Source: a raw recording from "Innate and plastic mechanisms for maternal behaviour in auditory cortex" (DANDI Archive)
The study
The authors image calcium in excitatory or inhibitory neurons of the auditory cortex of female mice while playing tones, pup distress calls and tempo-morphed calls. They ask how much of the cortex's sensitivity to pup calls is innate and how experience with pups and oxytocin shape it.

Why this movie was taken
It is one of a series in which a virgin female was imaged before co-housing with a mother and litter, at first pup retrieval, and 24 h and 48 h later. This one is from 48 h. Prototypical calls (most common interval between syllables) and non-prototypical calls were played; the file name lists j8a (prototypical), j1a and j3a (non-prototypical). Sound times are not stored. Two-photon imaging in vivo of a calcium indicator (type not recorded) in excitatory neurons; a cell brightens as calcium rises with firing. One grey panel, one frame per 0.256 s, 59.14 s shown, from raw frames 616-849 of 1220. Each frame is a running mean of 3 (0.8 s), spatially smoothed, so brief events are blurred. Contrast is fixed; motion and bleaching are uncorrected; scale not recorded; orientation may be rotated or mirrored. Nobody chose this excerpt for what it shows; it may be uneventful.

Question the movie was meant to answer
Which excitatory neurons, if any, change brightness while prototypical and non-prototypical calls are played, and when?

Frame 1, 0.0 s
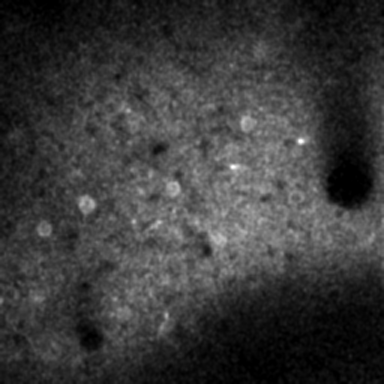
Excitatory neurons of the auditory cortex lie here in a mesh of dendrites and axons, or neuropil, and most cell bodies are barely brighter than that mesh. In auditory cortex generally, sound-driven input from the thalamus and neighbouring cortical cells depolarises these neurons. Spikes open voltage-gated calcium channels, and the indicator brightens within a fraction of a second, then fades as calcium is pumped out and buffered. Local inhibition usually keeps firing sparse. The experiment asks whether, after 48 h with a mother and litter, these cells respond to pup calls of typical and atypical tempo; oxytocin is thought to help tune them.

At this moment only a handful of somata stand out. Some, including one beside the large vessel, are rings, as expected when a cytosolic indicator is kept out of the nucleus; others look more filled, which could mean higher calcium, more indicator or a different optical section. A single frame cannot separate these. Two compact, very bright spots are smaller than somata and may be dendrite segments or autofluorescent deposits. The large unlabelled voids are probably blood vessels, whose blood absorbs light and shadows tissue beneath. The frame therefore sets a baseline, with no response yet shown.

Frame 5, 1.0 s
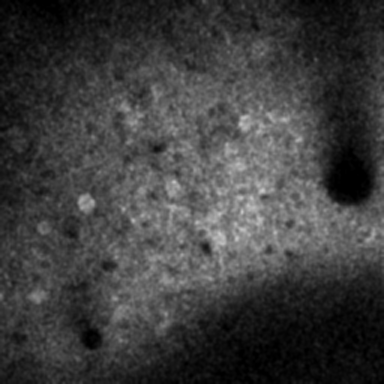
The two compact bright spots are probably short stretches of dendrite or axon whose calcium is falling. Both lose about half their brightness within 0.5 s and are nearly gone by 1.0 s. Fixed autofluorescent deposits would not do that unless they left focus, and the section hardly changes: the small unlabelled dark profiles and the steadier somata keep their form, and the tissue moves sideways by less than a tenth of a cell body. A slight depth shift at the very start cannot be excluded, because the ringed soma beside the large vessel also loses its faint outline.

A dim ringed soma far from that vessel fades over the same second, which could be the tail of earlier firing, while its brighter neighbour stays nearly steady. Thin processes, perhaps dendrites, come into view below two central somata.

The neuropil brightens by several per cent. That could be calcium entering many dendrites and axons together, but a small focus change could do the same. No cell body shows a clear separate rise, so a call response is not established.

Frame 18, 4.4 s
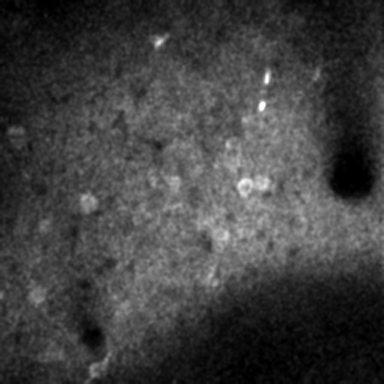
Several fine processes light up in turn while the imaging plane is still steady, so calcium entering short stretches of dendrite or axon is the likeliest cause. From about 2.6 s a spot beside the large vessel appears, then an oblique segment beneath the central somata, a fragment far from them and a pair of compact spots above a central soma, most peaking near 3.6-4.1 s. Somata and unlabelled vessel profiles keep their form until about 4.1 s. The pair lies well away from the two spots seen at the start, so it is a different structure. Its two members brighten together, elongate and have faint signal between them, which suggests one dendrite. In other work such dendritic transients accompany back-propagating spikes or local dendritic spikes (PMC6664352).

From about 4.1 s the tissue does begin to move. The soma below the pair fades, a process emerges beside the smaller vessel and vessel outlines change. At the same moment two adjacent central somata brighten, one as a crisp ring. Shared input could have let calcium into both, but they may simply have come into focus, so a call response remains unproven.

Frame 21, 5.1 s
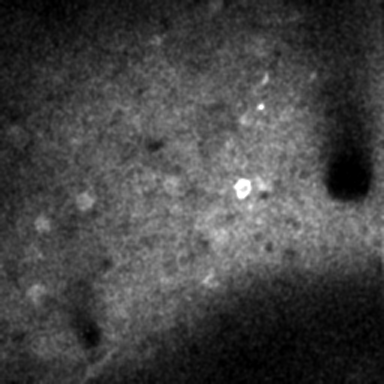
One excitatory neuron in the central neuropil is now probably firing a burst, the clearest candidate for real activity so far. The ringed soma of the earlier pair brightens steeply between 4.4 and 4.9 s, then stays near its peak at 5.1 s. Its dim nucleus remains visible throughout, so the section still passes through the cell's middle, and calcium entering the cytoplasm with repeated spikes explains much of the rise. The 0.8 s averaging blurs the true onset.

Its neighbour gains only a little and is dimmer again by 5.1 s, which weakens the idea that shared input drove both cells. The compact bright spots and the distant fragment also fade, and the process by the smaller vessel changes form. The tissue is clearly moving: it slides sideways by about a quarter of a cell body, most at about 4.6-4.9 s, and the soma below the bright spots almost disappears, so depth has changed too. That could account for the neighbour's rise and loss and for some of the active cell's gain.

Such isolated firing would fit sparse cortical coding, but without sound times it could be a call response or spontaneous.

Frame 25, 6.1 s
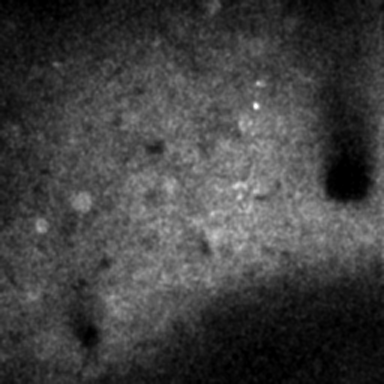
The bright excitatory neuron has probably slipped out of the imaging plane, so its calcium may not have fallen as fast as its signal. Its ring collapses between 5.1 and 5.6 s into two patches, which partly rebrighten at 5.9 s and fade again by 6.1 s. Calcium clearance should dim a soma smoothly and leave its ring shape intact. The 0.8 s averaging means the underlying loss may have been almost instantaneous, too fast for many calcium indicators. The remaining patches are probably the soma's edge or proximal dendrites, as a thin process appears beside them.

Other structures support movement: the process by the smaller vessel disappears, one distant soma dissolves into neuropil and another becomes more compact. I should therefore downgrade the earlier burst from probable to possible, since the cell may also have entered focus as it brightened. No other soma shows a convincing rise, so a call response remains unproven.

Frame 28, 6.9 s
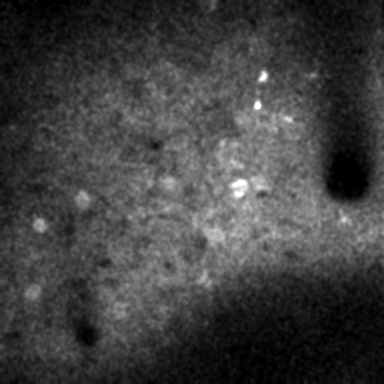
The bright excitatory neuron is coming back into the imaging plane, probably still holding raised calcium or simply rich in indicator. Its two patches at 6.1 s widen into a cap with a spot beneath by 6.4 s, then join by 6.9 s into a compact soma with a narrow dimmer interior. That order fits a section moving from the cell's edge back through its body, and it supports the earlier reading that the loss of signal was not calcium clearance.

Its dimmer neighbour returns too, a ring-like soma emerges nearby, and the bright pair strengthens, its far member changing from a streak to a compact spot. A small unlabelled dark profile, probably a vessel, shrinks meanwhile, which calcium cannot explain.

The neuron does gain more than the somata around it, so extra firing during its return remains possible. But the pair reappearing together, as at 4.4 s, makes refocusing a stronger explanation for that first rise, and still no call response is established.

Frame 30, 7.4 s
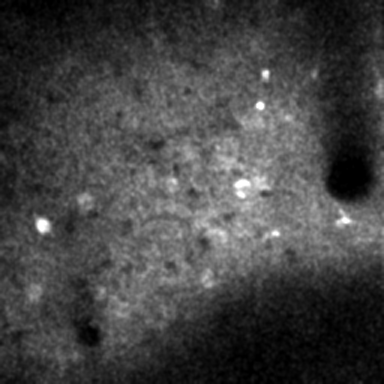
An excitatory neuron far from the large vessel is now probably firing, because its soma brightens slightly by 7.2 s and then steeply by 7.4 s, more than doubling since 6.9 s, while staying round and at almost the same size. Calcium entering with a burst of spikes would produce such a rise without changing the cell's outline. Its two nearest somata hardly change over the same half second, so any activity is confined to this cell and is not explained by a general gain in focus.

The tissue is still moving, however, and reaches its second large displacement at about 7.2 s. The bright central neuron separates again into a cap and a spot, much as at 6.4 s, because a different section of it is sampled. The pair of bright spots, probably one dendrite, is near its peak. A branched process sharpens beside the large vessel, where a spot also lit up at about 3.1 s before the tissue moved, so dendritic or axonal calcium may contribute there. A small fragment appears between it and the central somata. If the distant soma's brightness outlasts the movement and then decays smoothly, firing becomes more likely still, though a link to calls would remain untested.

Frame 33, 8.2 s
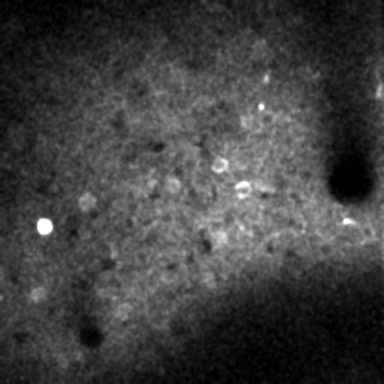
Two excitatory neurons brighten as the tissue slides back towards its starting position, and firing explains them better than focus. The distant soma goes on brightening until it exceeds the display range, so its filled look is saturation hiding the ring rather than evidence about its nucleus. In the central neuropil a second neuron forms from a diffuse patch into a crisp ring by 7.9 s and is brighter at 8.2 s. The section now resembles the one before the movement, when the distant soma was only a dim ring and no ring was visible at the second neuron's place. Simply returning there would not make either cell bright. Calcium entering with spikes during the movement probably did, although the precise section is not yet restored.

The first central neuron's cap and spot are joined by thin sides into a ring around a dim nucleus by 7.9 s, as expected when the section passes nearer its middle, while its total signal is already falling slightly. The branched process beside the large vessel loses its branch and the small fragment near it fades. None of these changes can be tied to a call.

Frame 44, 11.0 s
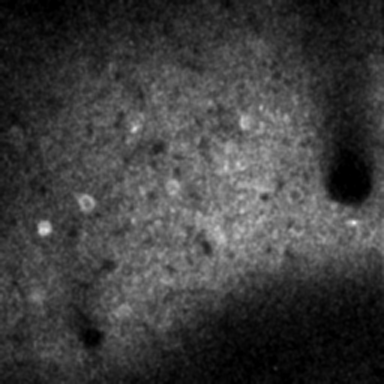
Three excitatory neurons are now probably clearing calcium after firing. The distant soma stays at the display limit to about 9.2 s, then fades progressively by 11.0 s while remaining round, as pumps and buffers lower calcium. Its interior still looks filled as it dims, which could be out-of-focus light from bright cytoplasm above and below the nucleus, or some indicator inside it.

The two central ringed neurons fade over the same seconds. Both weaken gradually from about 9.2 s, look like broken arcs or bars as they near the brightness of the neuropil at 9.7 s, and merge into it by about 11.0 s. The tissue is nearly stationary until about 10.2 s, while most of this loss occurs, so calcium clearance explains it better than loss of focus. A small final slide back to the starting position between about 10.2 and 11.0 s may remove the rest.

A thin oblique segment lights at 9.2-10.0 s at the place where one lit near 3.6 s, and a compact spot near the large dark border at 8.7-10.0 s. With the section steady, brief calcium entry into dendrites or axons is plausible. No link to a call is established.

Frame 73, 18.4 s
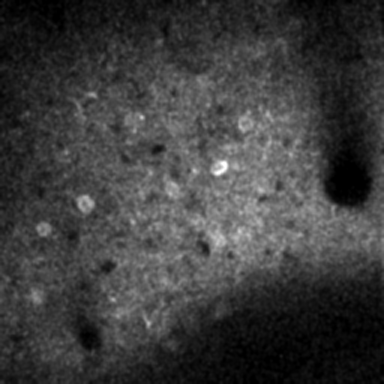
The excitatory neuron far from the large vessel very probably fires again. Its calcium signal is still declining to about 15.1 s, rises sharply by 15.9 s and falls by half in about 1.5 s, so that it is low again at 18.4 s. The soma stays round and in place, its nearest neighbour changes little and the unlabelled vessels keep their form, so a second calcium transient explains this better than refocusing. At 15.9 s its interior is dim, as expected of a cytosolic indicator.

Of the two central neurons, the one that formed a ring at 7.9 s brightens again, from faint at 14.8 s to intense at 17.2-18.4 s. The other, which brightened first at 4.4 s, stays silent. Firing is likely, and its ring sharpens because the cytoplasm now stands out from the neuropil.

Short processes flash at 13.3-16.9 s, one beside the large vessel where a process lit before. At 16.4-17.2 s long branching processes, probably dendrites or axons, brighten together across the neuropil, some curving round a dim patch, and mostly fade by 18.4 s. The section is steady, so calcium probably entered one branching arbor, or several driven together. Without sound times, none can be tied to a call.

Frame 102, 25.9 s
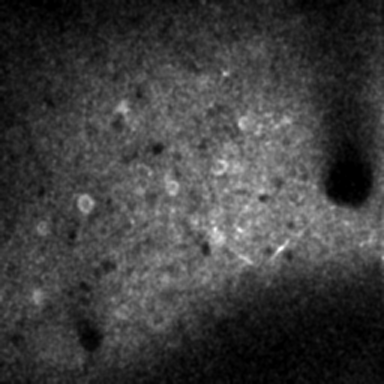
Excitatory neurons and fine processes keep producing separate calcium transients while the section stays put: the steady distant soma and the unlabelled vessels hold their form throughout. The neuron beyond that steady soma, the same cell that fired near 7 and 15.9 s, rises again from 21.8 s, peaks at about 22.5 s and is back near baseline by 24.6 s. This third transient is smaller, so probably fewer spikes.

The central ringed neuron weakens gradually to 21.5 s, partly recovers to a clear ring at 23.3 s and is faint again by 24.6 s. Its calcium probably falls after the burst and is topped up by a little more firing. Its ring breaks up only as it nears the brightness of the neuropil.

Two bright segments, away from the pairs seen earlier, appear at 19.5 s and fade by about 21.8 s. The processes curving round the dim patch light up again together at 22.8-24.3 s, at the same places as at 17.2 s. Such repeated, brief filling of the same branches fits one arbor activated again, perhaps by back-propagating or local dendritic spikes. By 25.9 s straight processes light up near the dark border. No call response is established.

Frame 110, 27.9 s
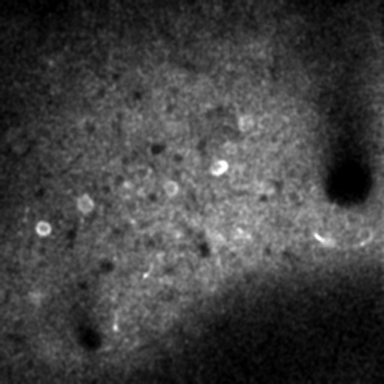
The neuron beyond the steady distant soma fires again, in the fourth calcium transient of the same cell after those near 7, 15.9 and 22.5 s. It is faint until 27.1 s, gains slightly by 27.6 s and then jumps to a bright, complete ring at 27.9 s. Its nearest neighbour barely changes over that last step, and the soma keeps its place and size, so calcium entering its cytoplasm with a burst explains this better than refocusing.

The central ringed neuron brightens about a second earlier, from a weak arc at 25.9 s to an intense soma by 26.9 s, and stays bright, so it is probably firing again. A small spot comes and goes beside it and may be its dendrite. The two somata do not rise together, which gives no sign of a shared call response.

Below the large vessel a long curved process, probably a dendrite, emerges at 26.1 s, peaks near 27.0 s and then fades. Straight processes nearby light slightly before it, from 25.6 to about 27 s, and others flash elsewhere. Somata and vessels show no change of section, so this favours calcium entering different branches in succession over a movement through them.

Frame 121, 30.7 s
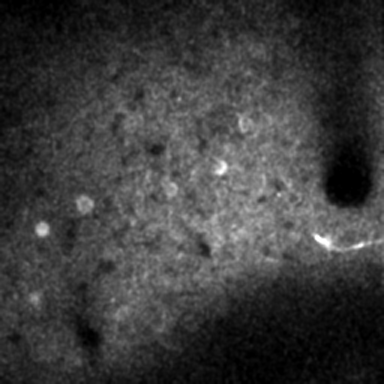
The distant neuron very probably fired its strongest burst since the one near 7 s, and its calcium is now being cleared. It climbs from the ring at 27.9 s to a very bright disc by 28.4 s, holds at the display limit until about 29.2 s, then fades smoothly to 30.7 s while its nearest neighbour stays steady. It loses half its signal in about 1.5 s, within the range reported in mouse cortex for one common slow indicator (1.8 ± 1.1 s, PMC4177405), although the indicator here is unknown. Two small spots beside it brighten with it from about 28.2 s and are gone by 30.0 s. They may be its dendrites, where back-propagating spikes admit calcium and a high surface-to-volume ratio speeds clearance.

The soma still looks filled when dim. Light from cytoplasm above and below the nucleus, or some calcium and indicator inside it, could do this.

The central neuron dims to a crescent, probably by calcium decay, since its surroundings do not change section. The process below the large vessel almost vanishes by 29.2 s, then returns longer and brighter at 30.7 s in the same place, so its dendrite or axon probably received a second calcium influx. Nothing ties these events to a call.

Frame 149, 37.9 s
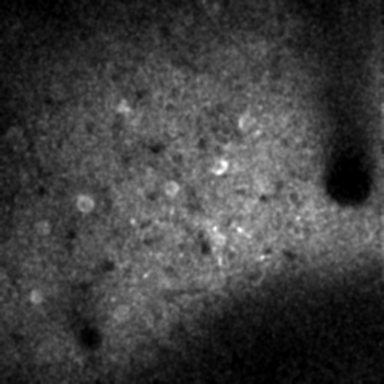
The distant excitatory neuron has now finished clearing the calcium from its latest burst. Its soma is dimmer at 32.0 s, weak by 33.0 s and only faintly above the neuropil from about 34.3 s, with no clear second rise by 37.9 s. It stays in place and its nearest neighbour holds its ring, so the return over several seconds fits pumping, buffering and the indicator's own kinetics. Near 32.0 s a row of small spots flashes beside it, and a soma closer to the smaller vessel brightens briefly, from about 31.7 to 33 s, probably a short burst of its own.

The central neuron brightens a little at 32.0 s, then fades progressively to almost nothing at 36.1 s and climbs back to a bright ring by 37.9 s. The fall and the recovery each take about two to four seconds, nearby rings and vessels keep their form, and its outline breaks up only when it is faint. Calcium clearance followed by renewed firing therefore fits better than leaving and re-entering focus.

The process below the large vessel disappears by 33.0 s. Compact spots below the central neuron, probably bits of dendrite or axon, and a small soma-like patch emerge at 37.6-37.9 s as that neuron recovers. Brief shared input is possible, but its source is unknown.

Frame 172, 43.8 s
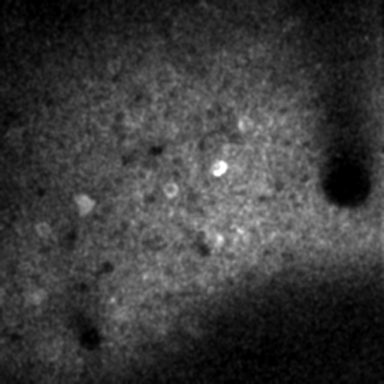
The central excitatory neuron probably keeps its calcium raised through continued firing. Having been nearly invisible at 36 s, it cannot simply be rich in indicator. Its soma reaches a plateau by 39.9 s, dims by about a fifth at 41.0-41.7 s, and is intense again at 42.5-43.8 s. That small dip and recovery suggest a pause in firing with calcium replenished before it is cleared, rather than one separate burst.

Below it, short bright segments, probably dendrite or axon, appear around 41.0 s, multiply by 41.7 s, then shrink to one at 42.8 s and nearly vanish by 43.8 s. Somata and unlabelled vessels keep their form, so brief calcium entry is more likely than a change of depth. One segment lies where others lit at 23.8 and 38.4 s, so the same branch is probably being activated repeatedly. An isolated spot far from these cells flashes from 39.9 to 42.2 s.

At 43.8 s the steady distant neuron looks more angular, as a small sideways movement, about a tenth of a cell body, begins. The distant neuron that burst earlier stays dim, and no call response is established.

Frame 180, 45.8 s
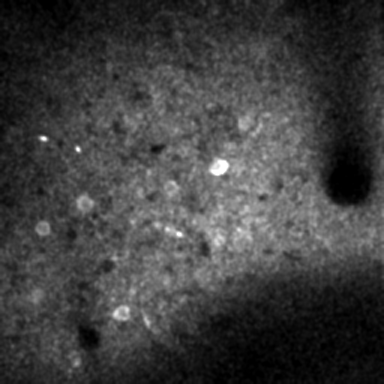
Several neurons and fine processes become active within about a second, the densest cluster of activity so far. An excitatory neuron near the smaller vessel goes from barely visible to a complete ring between 45.1 and 45.6 s and is brighter at 45.8 s, so it is probably firing. The distant neuron that burst earlier begins a fifth, smaller rise as a modest ring over the same interval. A thin process beside the first soma, at a place that also lit at 19.2 s, a beaded process that may be a varicose axon or dendrite, and two compact spots far from the central cells all brighten from about 45.1-45.6 s.

Just before, at 44.3-45.1 s, the curved process below the large vessel and segments under the central neuron light again and fade. The tissue slides sideways by about a seventh of a cell body near 44.5 s but has largely returned by 45.6 s, and vessels and steady somata keep their form. Calcium entering several cells' processes, perhaps through shared input or a change of brain state, therefore explains the cluster better than a new depth.

The central neuron stays intense and looks broader, as continued firing would make it. Which of these, if any, follows a call is unknown.

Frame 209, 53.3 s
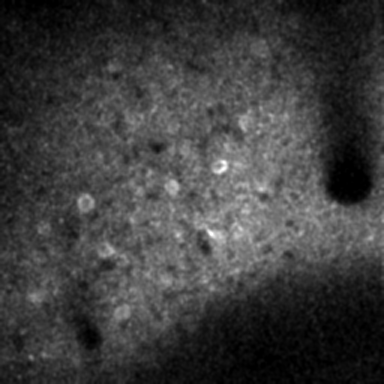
The excitatory neuron near the smaller vessel was probably brightened by a short burst. Its ring peaks at about 46.1 s, loses half of the added signal within about 0.8 s and is weak by 47.1 s, while a dim soma stays in place. It brightens modestly again around 51.5-52.7 s. The fall is faster than the distant neuron's, but small transients in other work often halve within a second (PMC4177405). The distant neuron's own small rise peaks near 46.6 s and is spent by about 48.4 s, so the two overlap without matching in shape.

The central neuron stays intense until about 52.7 s, with a shallow dip near 47.5 s, then dims by 53.3 s to a thinner ring around a clear nucleus. Its neighbours and the vessels hold their form, so calcium clearance after sustained firing is the likelier cause. Another soma emerges near a small dark profile at 53.3 s, perhaps beginning a transient of its own.

Faint processes curving round the dim patch light again at about 46.6 s. Short processes, probably dendrite or axon, flash at 48.9-50.4 s and elsewhere at 50.4-51.5 s, the first in a place that also lit near 27 s. Such repeats in a steady section favour calcium over movement, and no call response is established.

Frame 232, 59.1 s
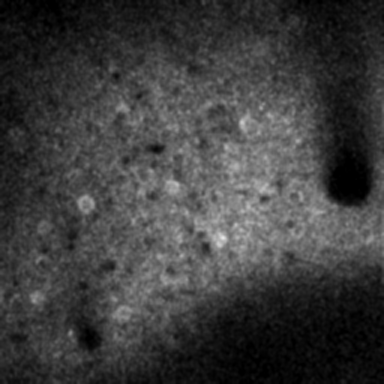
The central excitatory neuron has stopped firing, and its calcium falls until the cell can no longer be told from the neuropil. Its ring weakens from about 52.7 s, is faint by 54.0 s, barely detectable at 54.3 s and gone by about 55.8 s. The added signal halves in under two seconds, much like the distant neuron's decays, and the neighbouring rings and unlabelled vessels keep their form, so calcium clearance explains this better than a new depth. No dim soma remains because this cell is no brighter than the neuropil when silent, as it was at the start.

A soma beside the steady distant neuron brightens from about 53.5 s to a ring at 54.3 s, halves in about 0.8 s and is weak by 55.3 s. A brief burst is likely, because that neighbour and the vessels are unchanged. The soma that emerged near a small dark profile fades quickly, and another next to a dark profile below the central neuron is somewhat brighter from 54.8 s.

From 56.3 s activity is low: one compact spot flashes at 57.1-58.6 s, at the place of one of the two opening spots, and the soma near the smaller vessel brightens slightly near 58 s. The movie therefore offers several isolated calcium transients, but no demonstrable call response without sound times.

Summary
Excitatory neurons of auditory cortex report spiking here through calcium entry, which brightens their indicator quickly and fades as pumps and buffers lower calcium. Firing appears sparse: most somata stay close to the neuropil. One distant neuron gives the clearest activity, with strong bursts from 7.2 s and 27.6 s, a weaker one peaking at 15.9 s and small rises at about 22.5 and 46.6 s, halving in about 1.5 s after the larger ones, while its neighbour keeps its ring. A central neuron is bright at 7.9-9.2 s, around 17-18 s, from 26.6 to about 33 s and from 38 to 52.7 s, and fades into the neuropil between and after. Another central neuron brightens only at 4.4-10 s, mixed with tissue movement. Single somata flash briefly near 32, 46 and 54.3 s. Fine processes, probably dendrites or axons, flash for about a second, often in the same places. The tissue moves clearly only at about 4-8 s, settling by 11 s. Later shifts are sideways and small, and vessels and steady somata keep their form.

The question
The movie answers this only in part. It shows that a few excitatory neurons brighten at their own times: very probably the distant neuron, probably the later central one, and briefly a few others. At most two somata rise together, near 45.3-46.1 s, amid a cluster of flashing processes. Whether any change follows a prototypical or non-prototypical call cannot be answered at all, because sound times are missing. Nor can this single session show an effect of co-housing. Stimulus times and repeated presentations of each call would be needed.

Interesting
1. Fine processes light up repeatedly in the same places. The branches curving round a dim patch brighten together at 17.2 and 23.0 s and faintly at 46.6 s. They may belong to one arbor, filled with calcium by back-propagating or local dendritic spikes (PMC6664352), or be axons driven together. Flashes cluster in time more than chance predicts, though branches of one cell inflate this. Confidence is good that they are calcium, low on their source. Volumetric imaging with a structural marker would trace them. Two spots beside the distant neuron, bright at 28.2-30.0 s and clearing before its soma, are candidates for its own dendrites.

2. The central neuron stays bright for about 14 s (38-52.7 s), against a few seconds for the distant neuron's bursts. Since it is invisible when silent, rich indicator alone does not explain it. It may fire persistently, perhaps in an arousal-dependent state. Confidence is moderate for firing and low for the cause. Targeted electrical recording during imaging would test it.

3. The one large tissue movement, at 4-8 s, coincides with rises in three neurons (from 4.4, 7.2 and 7.7 s). The animal's movement or arousal may have driven them; locomotion has diverse effects on auditory cortical neurons and on average reduces sound-evoked responses (PMC10499203). Confidence is low, because it is one episode and focus changed. Recording face, pupil and locomotion, then comparing still and moving periods, would test it.

